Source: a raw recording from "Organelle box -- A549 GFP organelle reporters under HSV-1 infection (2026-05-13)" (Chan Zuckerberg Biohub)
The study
Live A549 human lung adenocarcinoma cells, each well carrying one GFP-tagged organelle marker, are left uninfected or given mCherry-tagged herpes simplex virus 1 (HSV-1) at MOI 3 and imaged every 3 h on a spinning-disk confocal.

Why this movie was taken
It is one of 16 fields of infected well B2 with the GOLGA2 marker; 9 fields of well A2 are the uninfected control. The collection pairs organelle reporters with virus signal over time; this field was not chosen for what it shows. Panels: top left, GFP-GOLGA2 (Golgi apparatus), maximum projection that may not span the whole cell depth; top right, label-free phase, one plane; bottom left, viral mCherry, a reporter of infected cells, one plane; bottom right, Hoechst (DNA), one plane. There are 8 frames, at 0, 3, 6, 9, 12, 15, 18 and 21 h after virus addition; 0.352 µm per pixel. Display contrast is fixed, with gamma 0.7 for fluorescence; the brightest parts can saturate. Bleaching, drift and focus are uncorrected. Cells can move, divide or detach unseen between frames. Fields of one well may overlap and are not independent replicates.

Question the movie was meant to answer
Over 21 h after virus addition, do the GOLGA2 signal, cell shape, viral mCherry and Hoechst-stained nuclei change, and if so when and in which cells?

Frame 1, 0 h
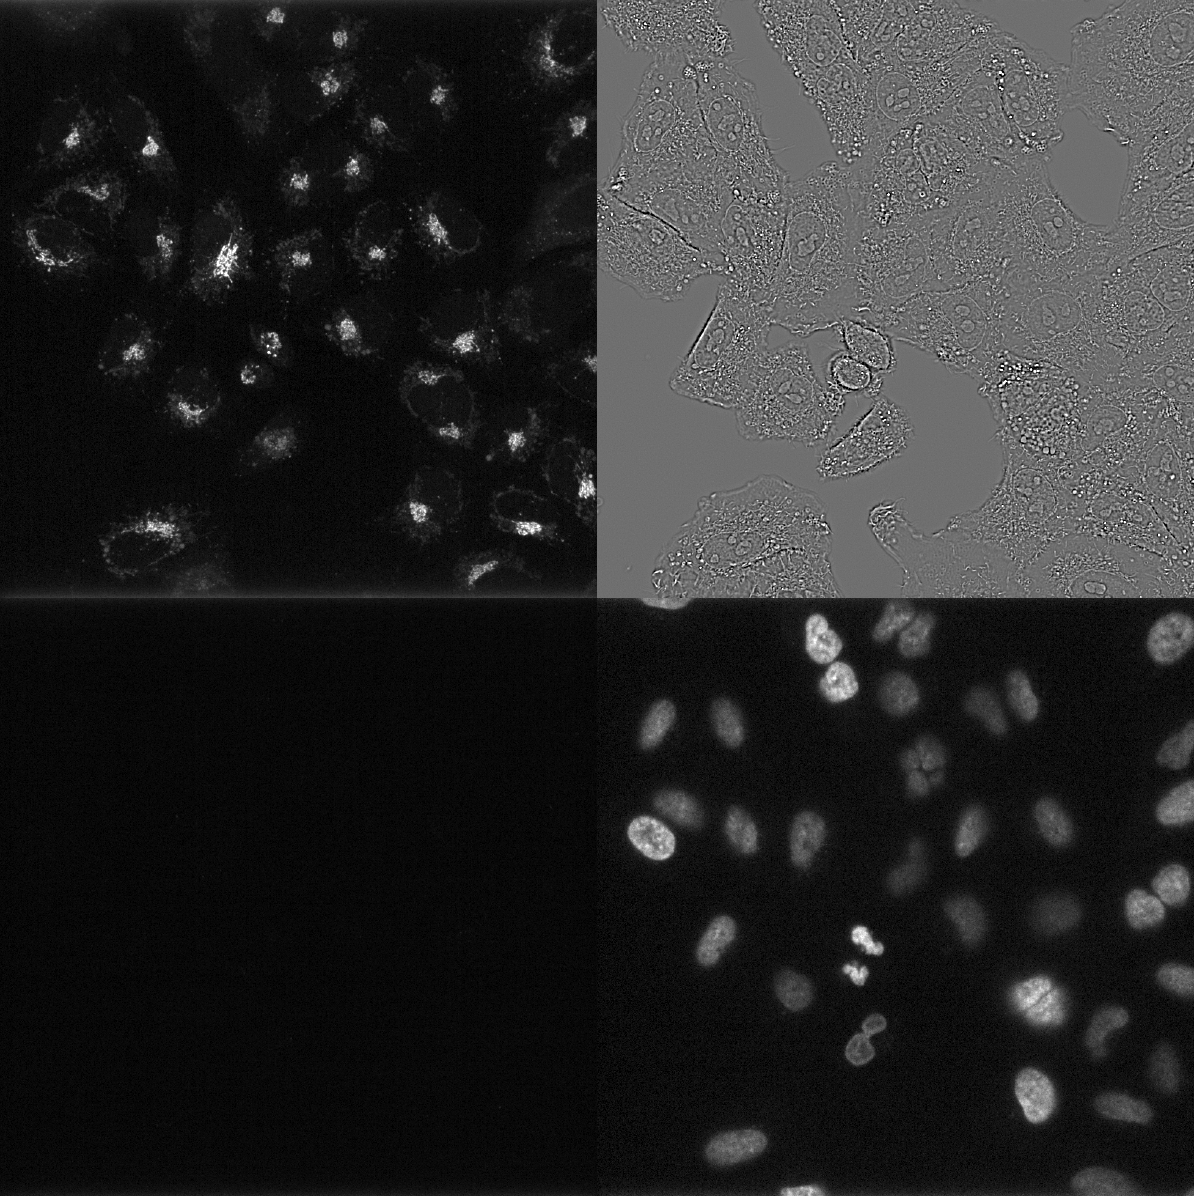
These A549 cells are in their pre-expression state, with an intact secretory system and no sign yet of a viral program. GOLGA2 (GM130) is a matrix protein on the cis-Golgi, where it helps tether vesicles arriving from the ER and maintain the linked stacks that microtubules and dynein normally gather near the centrosome. Most cells show that arrangement as a compact GOLGA2 cluster beside the nucleus, though in a few larger cells it extends around the nuclear rim.

HSV-1 is known to deliver its DNA to the nucleus, build replication compartments there, and use Golgi-derived or endosomal membranes for glycoprotein processing and envelopment, often dispersing the Golgi late. The experiment asks whether and when that happens here. Viral mCherry is at background, as expected before new viral protein accumulates; this cannot show which cells have taken up virus.

The cells are spread in flat, partly connected sheets, mostly with smooth, oval, textured nuclei. Two small, rounded neighbours have compact, bright chromatin and separate clumps of GOLGA2, probably daughters finishing mitosis and rebuilding their Golgi. A bilobed nucleus with rim-weighted Hoechst, a multilobed nucleus and a vacuole-rich cell are already present, so such irregularities cannot later be attributed automatically to infection.

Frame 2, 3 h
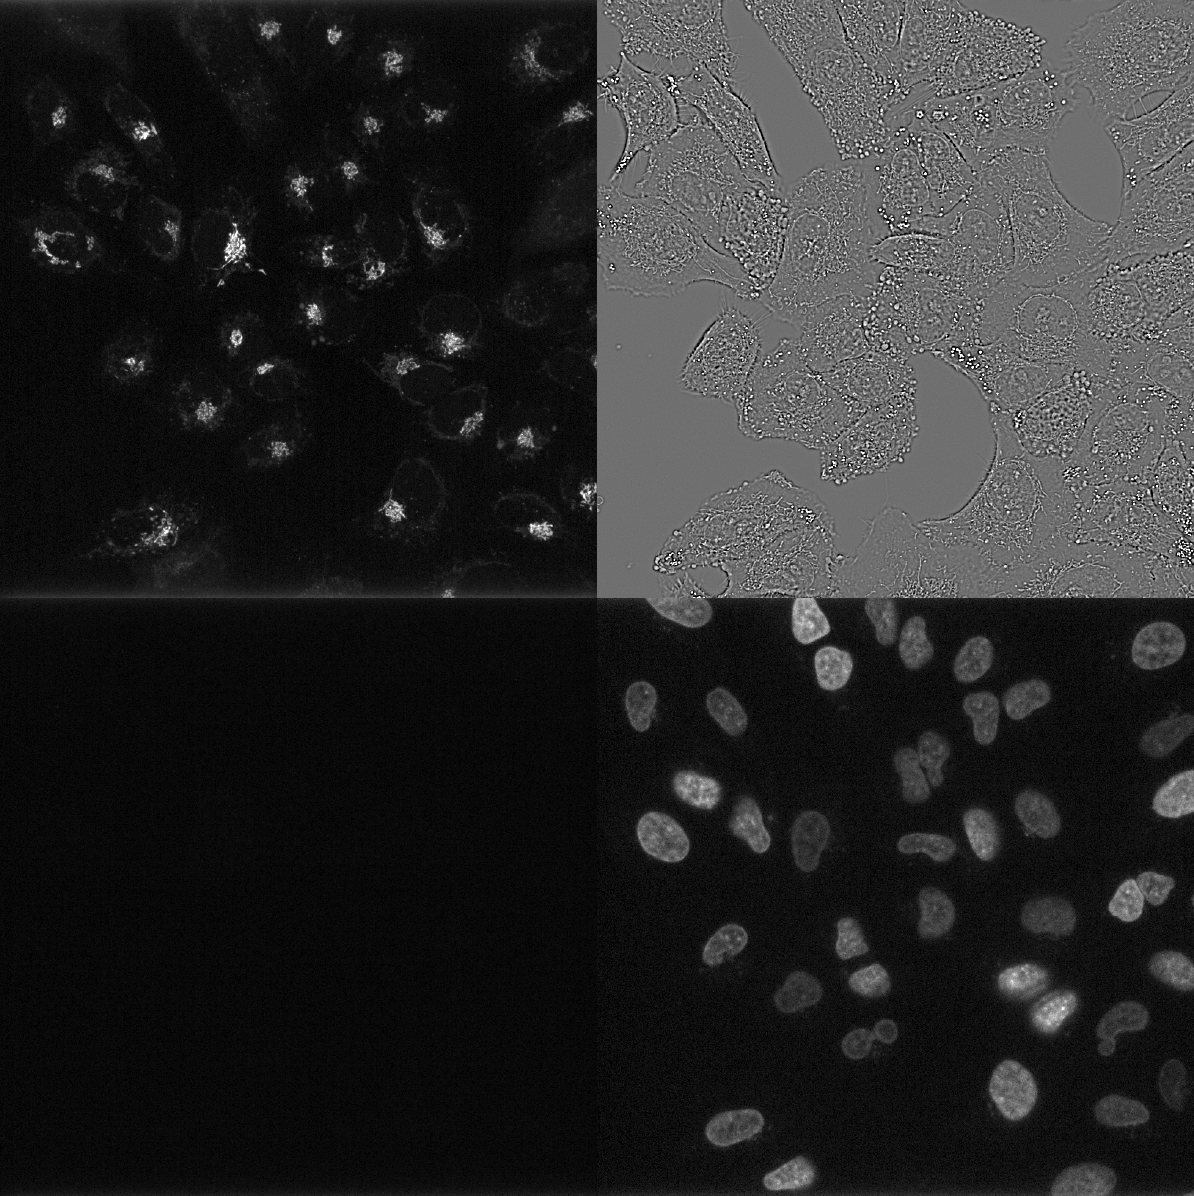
The cells are still running ordinary growth and movement, with no detectable viral reporter expression. The small mitotic pair has completed its exit into interphase: chromatin has decondensed into two larger nuclei, the daughters have flattened into the neighbouring sheet, and GOLGA2 clumps have gathered into a compact cluster beside each nucleus, consistent with Golgi reassembly.

Elsewhere GOLGA2 remains mostly juxtanuclear, so there is no general Golgi dispersal. Viral mCherry stays at background; in other work HSV-1 can begin immediate-early transcription by this time, but reporter protein needs time to accumulate and mature, so early infection is not excluded. Some cells at the upper left have narrowed and opened gaps, probably routine motility.

Nuclei are in sharper focus, so their clearer rims and texture are not evidence of chromatin remodelling. The “multilobed nucleus” now resolves as two abutting nuclei, probably in separate cells with their own Golgi; the bilobed nucleus persists.

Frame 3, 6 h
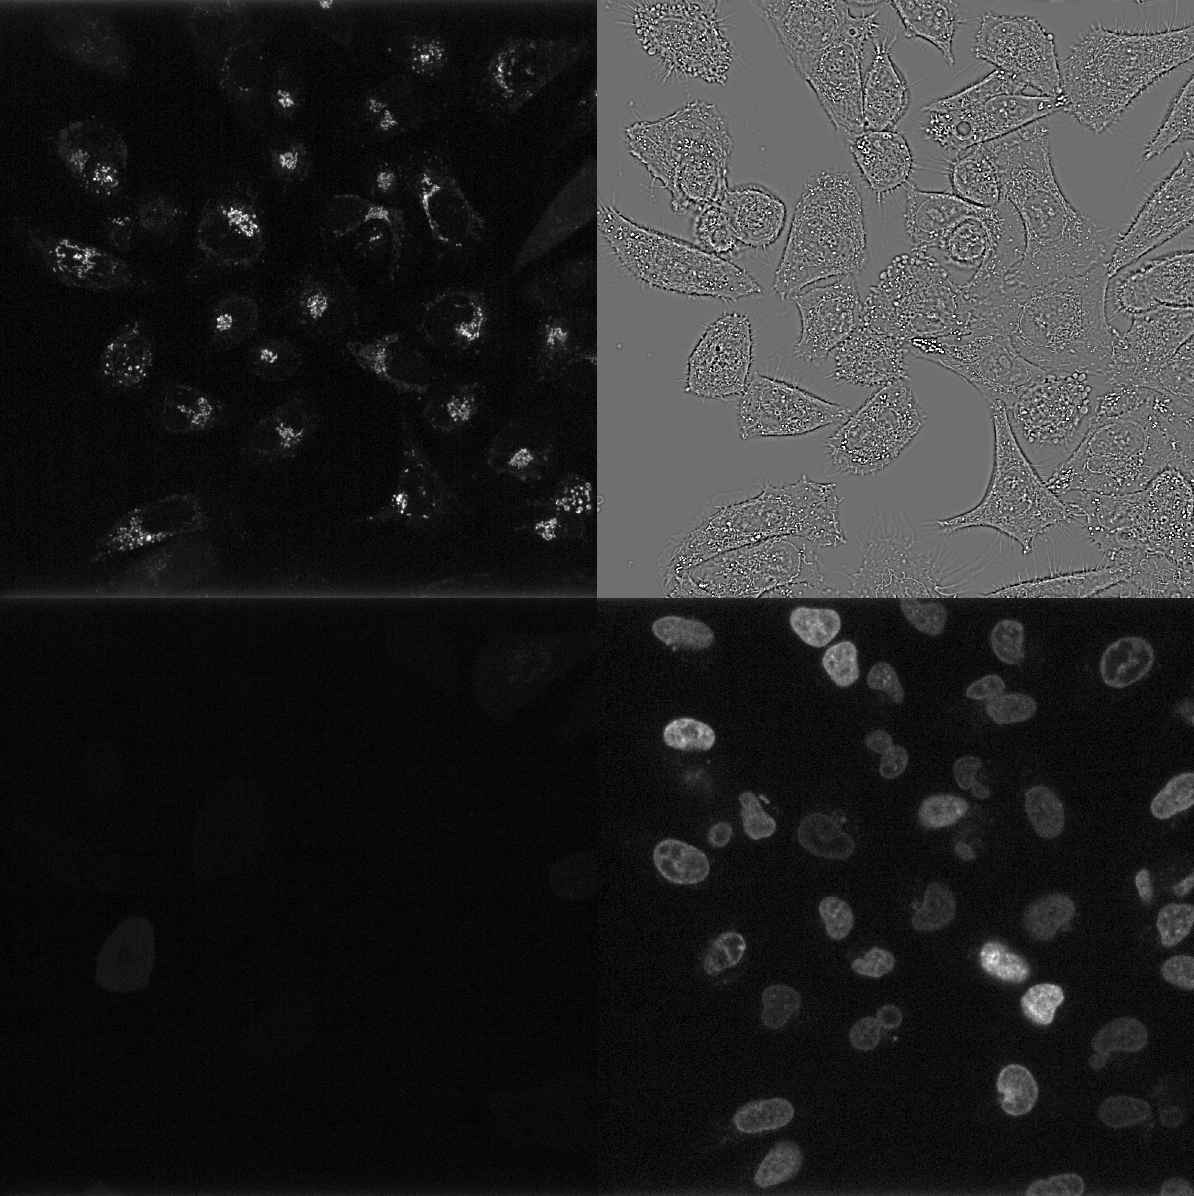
HSV-1 has now started making reporter-level protein in a few cells, and their nuclei are being reorganised. The clearest mCherry-positive cell, isolated on the left, has Hoechst-poor areas separated by bright strands and rim. In the large cell at the upper right, fainter mCherry already includes fine puncta over the nucleus, and chromatin is pushed to the nuclear edge with a central remnant. This fits viral replication compartments displacing host chromatin, although no label marks those compartments. A few other nuclei on the left show similar clearings with mCherry near background, so the reporter probably lags behind nuclear change.

In the clearest positive cell, GOLGA2 has gone from a compact cluster to scattered puncta, suggesting early Golgi fragmentation. Most other cells keep a juxtanuclear Golgi, and the upper-right cell's was already extended.

Cells across the field have also retracted, leaving thin retraction fibres; several have rounded, and bare substrate has risen from about 20% to 33% of the field. This makes "routine motility" less convincing for the narrowing at 3 h. Another field of the infected well also opened over this interval, while two uninfected fields kept closing, so the loss of spread area goes with infection or exposure to the inoculum. It includes cells with no detectable mCherry, so it either precedes the reporter or does not need it.

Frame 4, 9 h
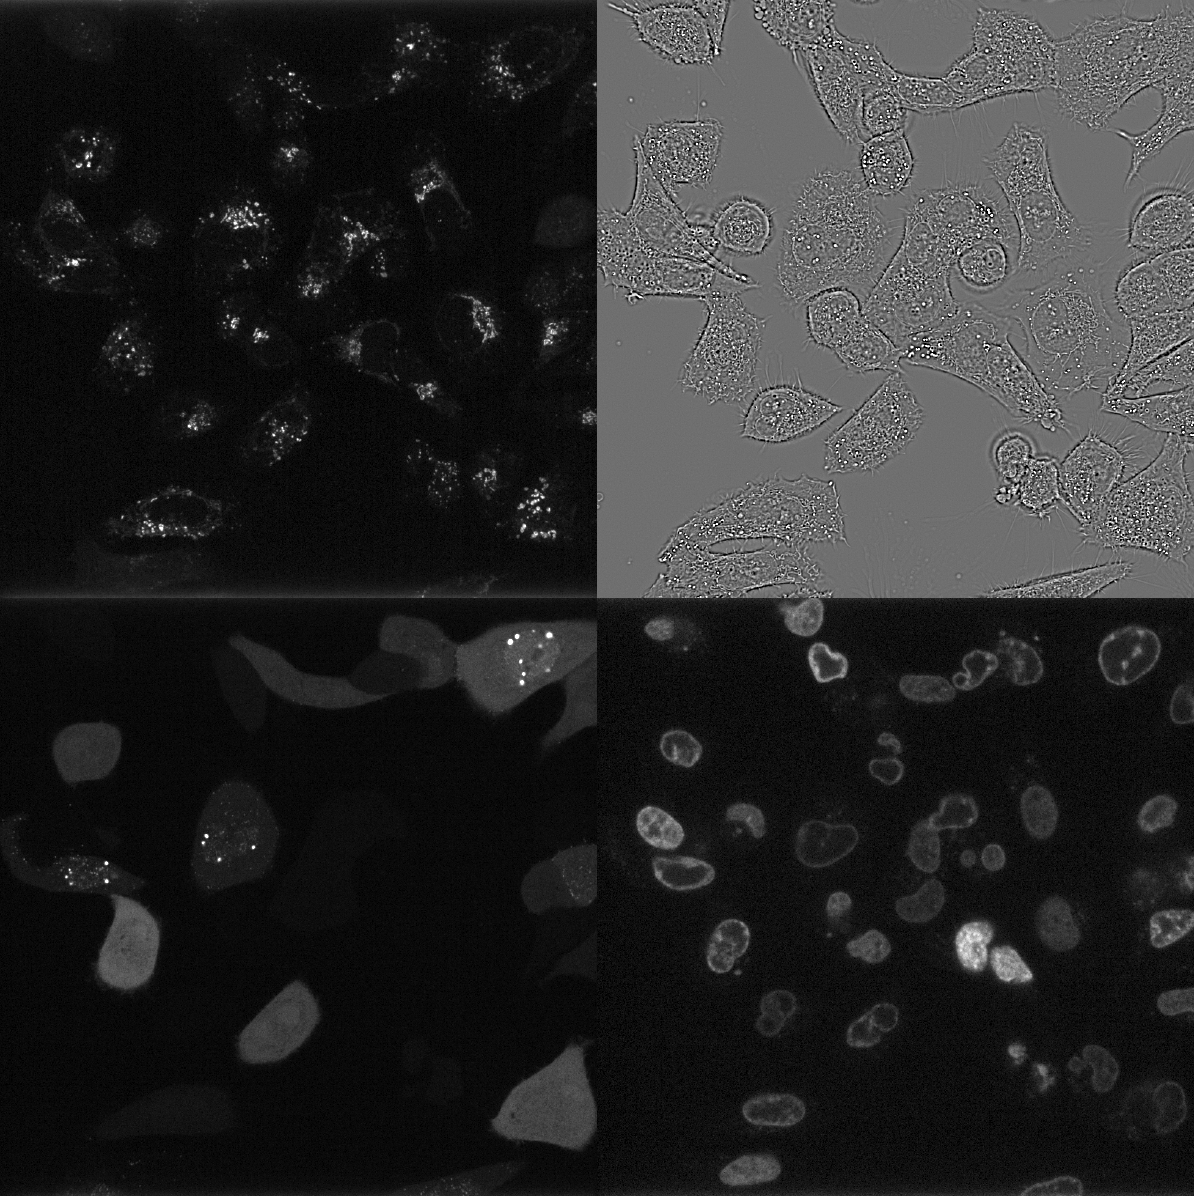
Viral gene expression has spread quickly but unevenly: about 14 of 42 nuclei lie in clearly mCherry-positive cells and about ten more in faint ones. That fits cells receiving different numbers of genomes or starting late; in other HSV-1 live imaging, onset varied by more than 3 h between cells (PMC5671993). In many cells mCherry is diffuse throughout. In several others, most clearly the flat upper-right, left and centre-left cells, it also forms bright foci over nuclei whose Hoechst is largely confined to the rim. The foci are probably sites where tagged viral protein gathers, perhaps replication or capsid-assembly sites, but the tagged protein is unknown.

In the centre, neighbours that had visible boundaries at 6 h now form one continuous body holding three nuclei and the same faint mCherry throughout, so viral glycoproteins have probably fused them. A small rounded cell against it stays separate.

GOLGA2 is scattered into puncta in several positive cells, whereas some low-mCherry cells keep compact or arc-shaped Golgi; the centre-left cell retains a loose cap. Two Hoechst-bright neighbours keep textured chromatin and no clear mCherry.

Some positive cells are well spread, yet bare substrate has grown further, to about 39% of the field, so the 6 h retraction has not reversed. At the lower right, where one spread cell stood, two small rounded, blebbing cells each hold a compact chromatin mass and their own GOLGA2 puncta; recent division is more likely than death.

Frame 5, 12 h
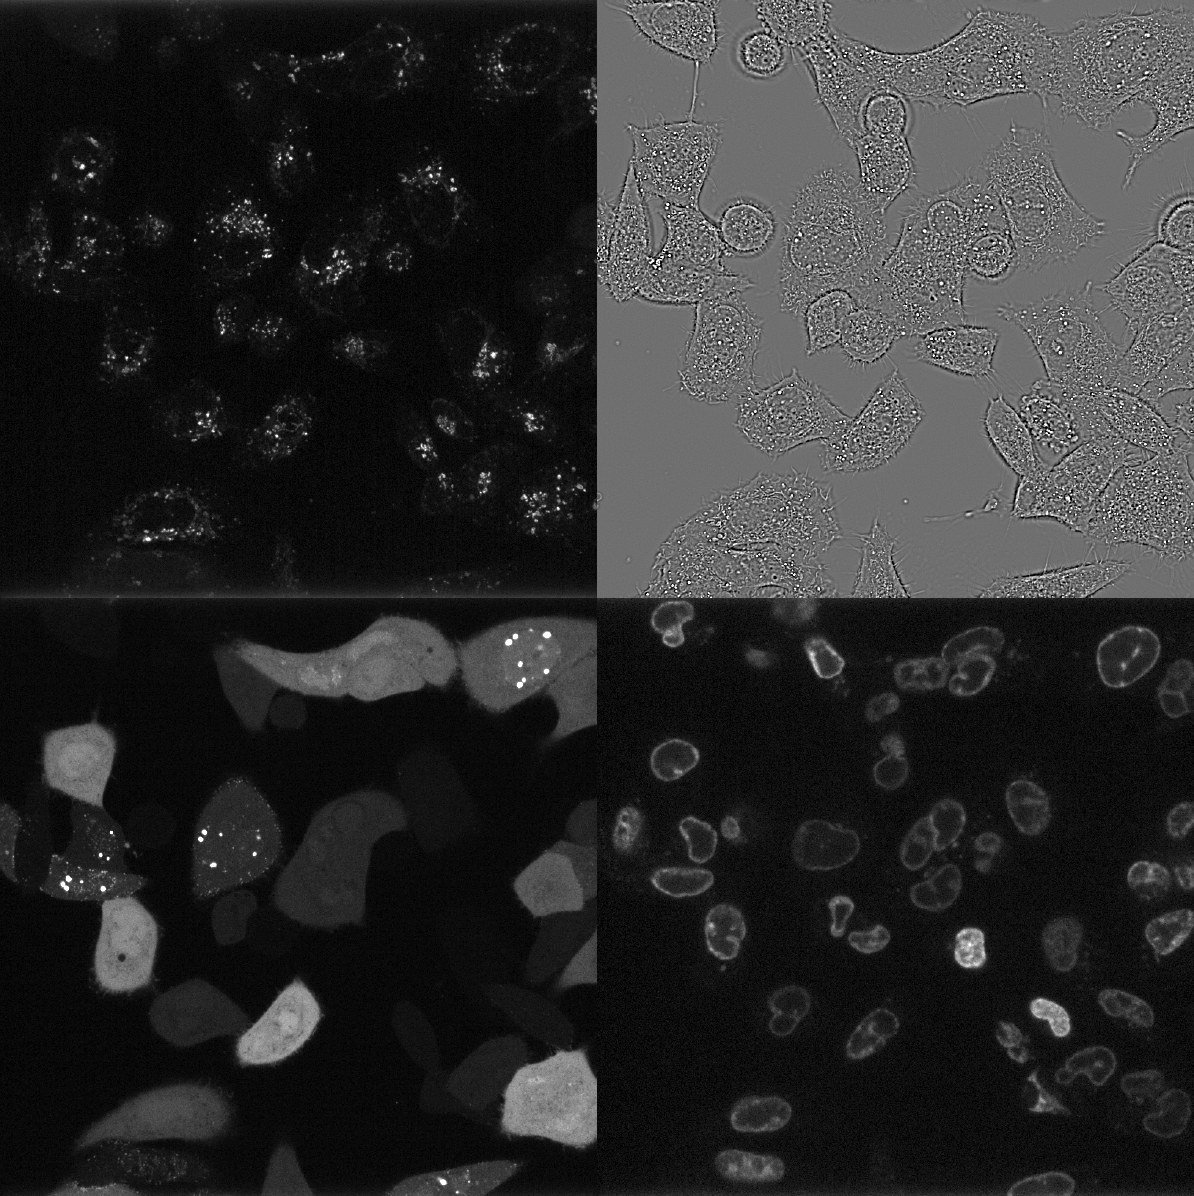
HSV-1 gene expression is rising and reaching later-expressing cells: mCherry intensifies in established cells, and the fused central mass and several lower-right cells become clear positives. Two patterns persist. Some cells fill with diffuse reporter, while the upper-right, left and centre-left cells keep or enlarge bright foci over marginated nuclei. Finer puncta now line the centre-left cell's margin, possibly virus particles or tagged protein reaching the surface.

Rim-weighted Hoechst is now common, and GOLGA2 is more scattered: continuous Golgi pieces are markedly smaller than at 9 h, and the centre-left cap has loosened into puncta, some already spread around the nucleus. The Hoechst-bright pair has separated, both keeping textured chromatin and near-background mCherry.

Along the top, the strip-shaped cell and the broad cell at its end still match in mCherry, as they did at 9 h, which would suit a shared cytoplasm. The oval cell lying against them has risen from about a third of their signal to equal it but keeps its outline, so it may simply overlap.

Most cells remain attached, though more than a third of the field is still bare. Two spread cells, each with a distorted nucleus and similar faint mCherry, now occupy the site of the lower-right blebbing pair, which supports division and re-spreading rather than death.

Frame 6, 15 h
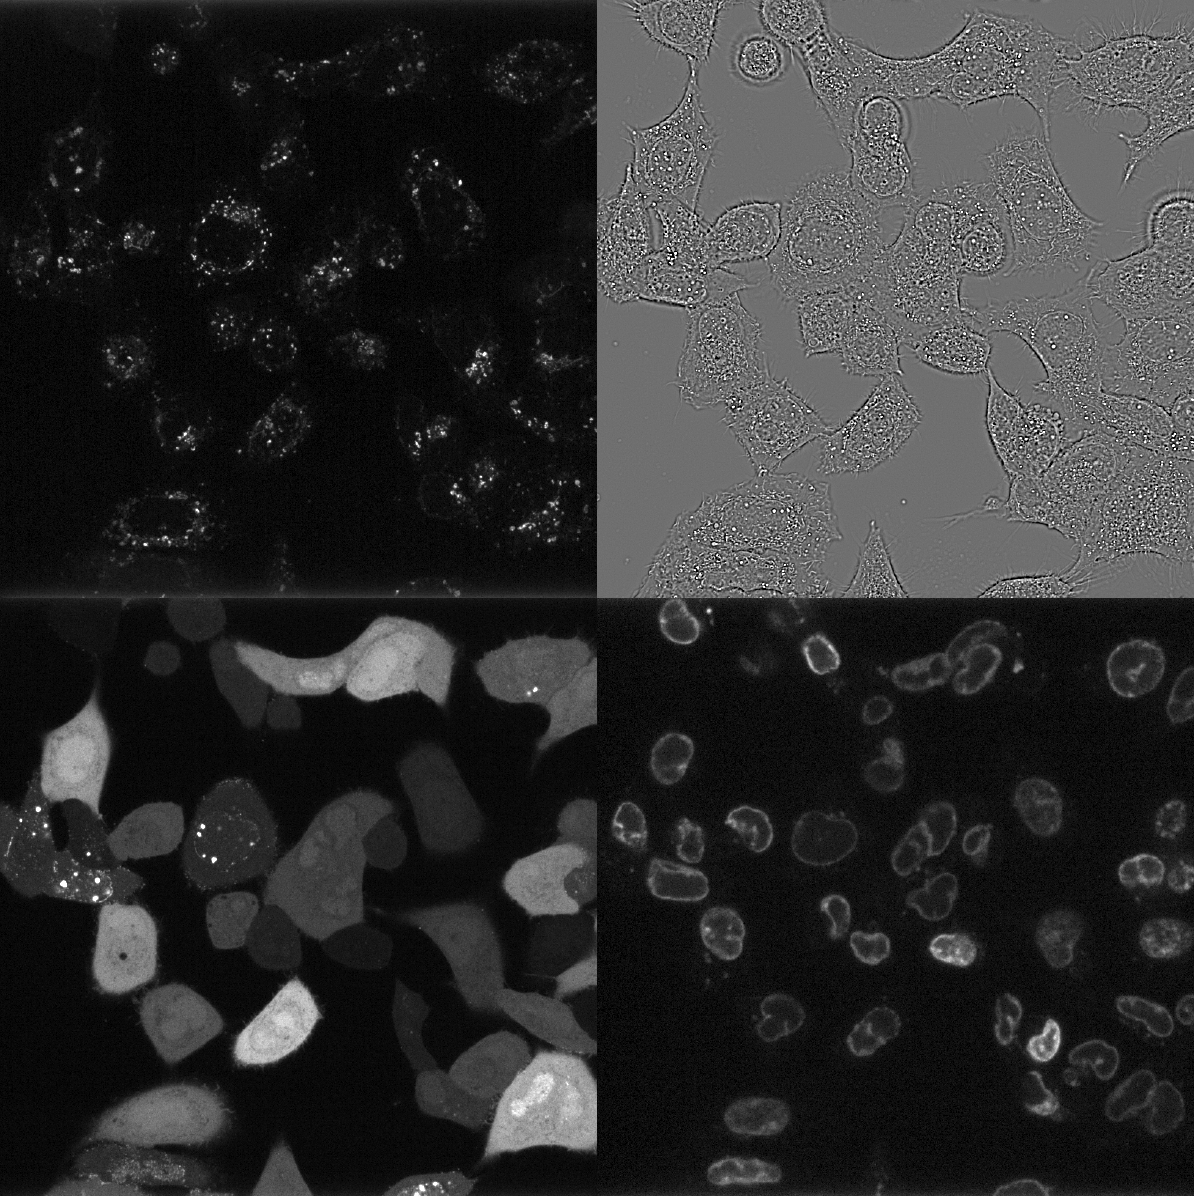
HSV-1 expression has now reached nearly every cell, with late starters catching up: formerly near-background cells in the centre and at the right contain diffuse mCherry, and the central cell of the Hoechst-bright pair now shows faint signal. Its partner is still near background, yet its two-lobed nucleus already has a bright rim and clearer interior, another case of nuclear change preceding visible reporter. This staggered onset fits unequal viral doses or secondary spread. A rounded cell at the left has re-spread while turning positive, so rounding there was not death.

In the bright lower-right cell, mCherry has accumulated inside two Hoechst-rimmed nuclei, probably in replication compartments. In the centre-left cell, large foci are slightly fewer and small puncta outline the nucleus, perhaps tagged protein or capsids at the nuclear envelope. The upper-right cell has lost most visible foci and retracted; focus could hide some.

GOLGA2 puncta now ring the centre-left and upper-right nuclei, and the flat cell to the right of the central mass has lost its cap to scattered puncta; some faint cells keep clusters.

Along the top, the oval cell has become about 1.5 times brighter than the strip and broad cell around it while keeping a sharp edge, so it remains separate; the strip and broad cell still match each other.

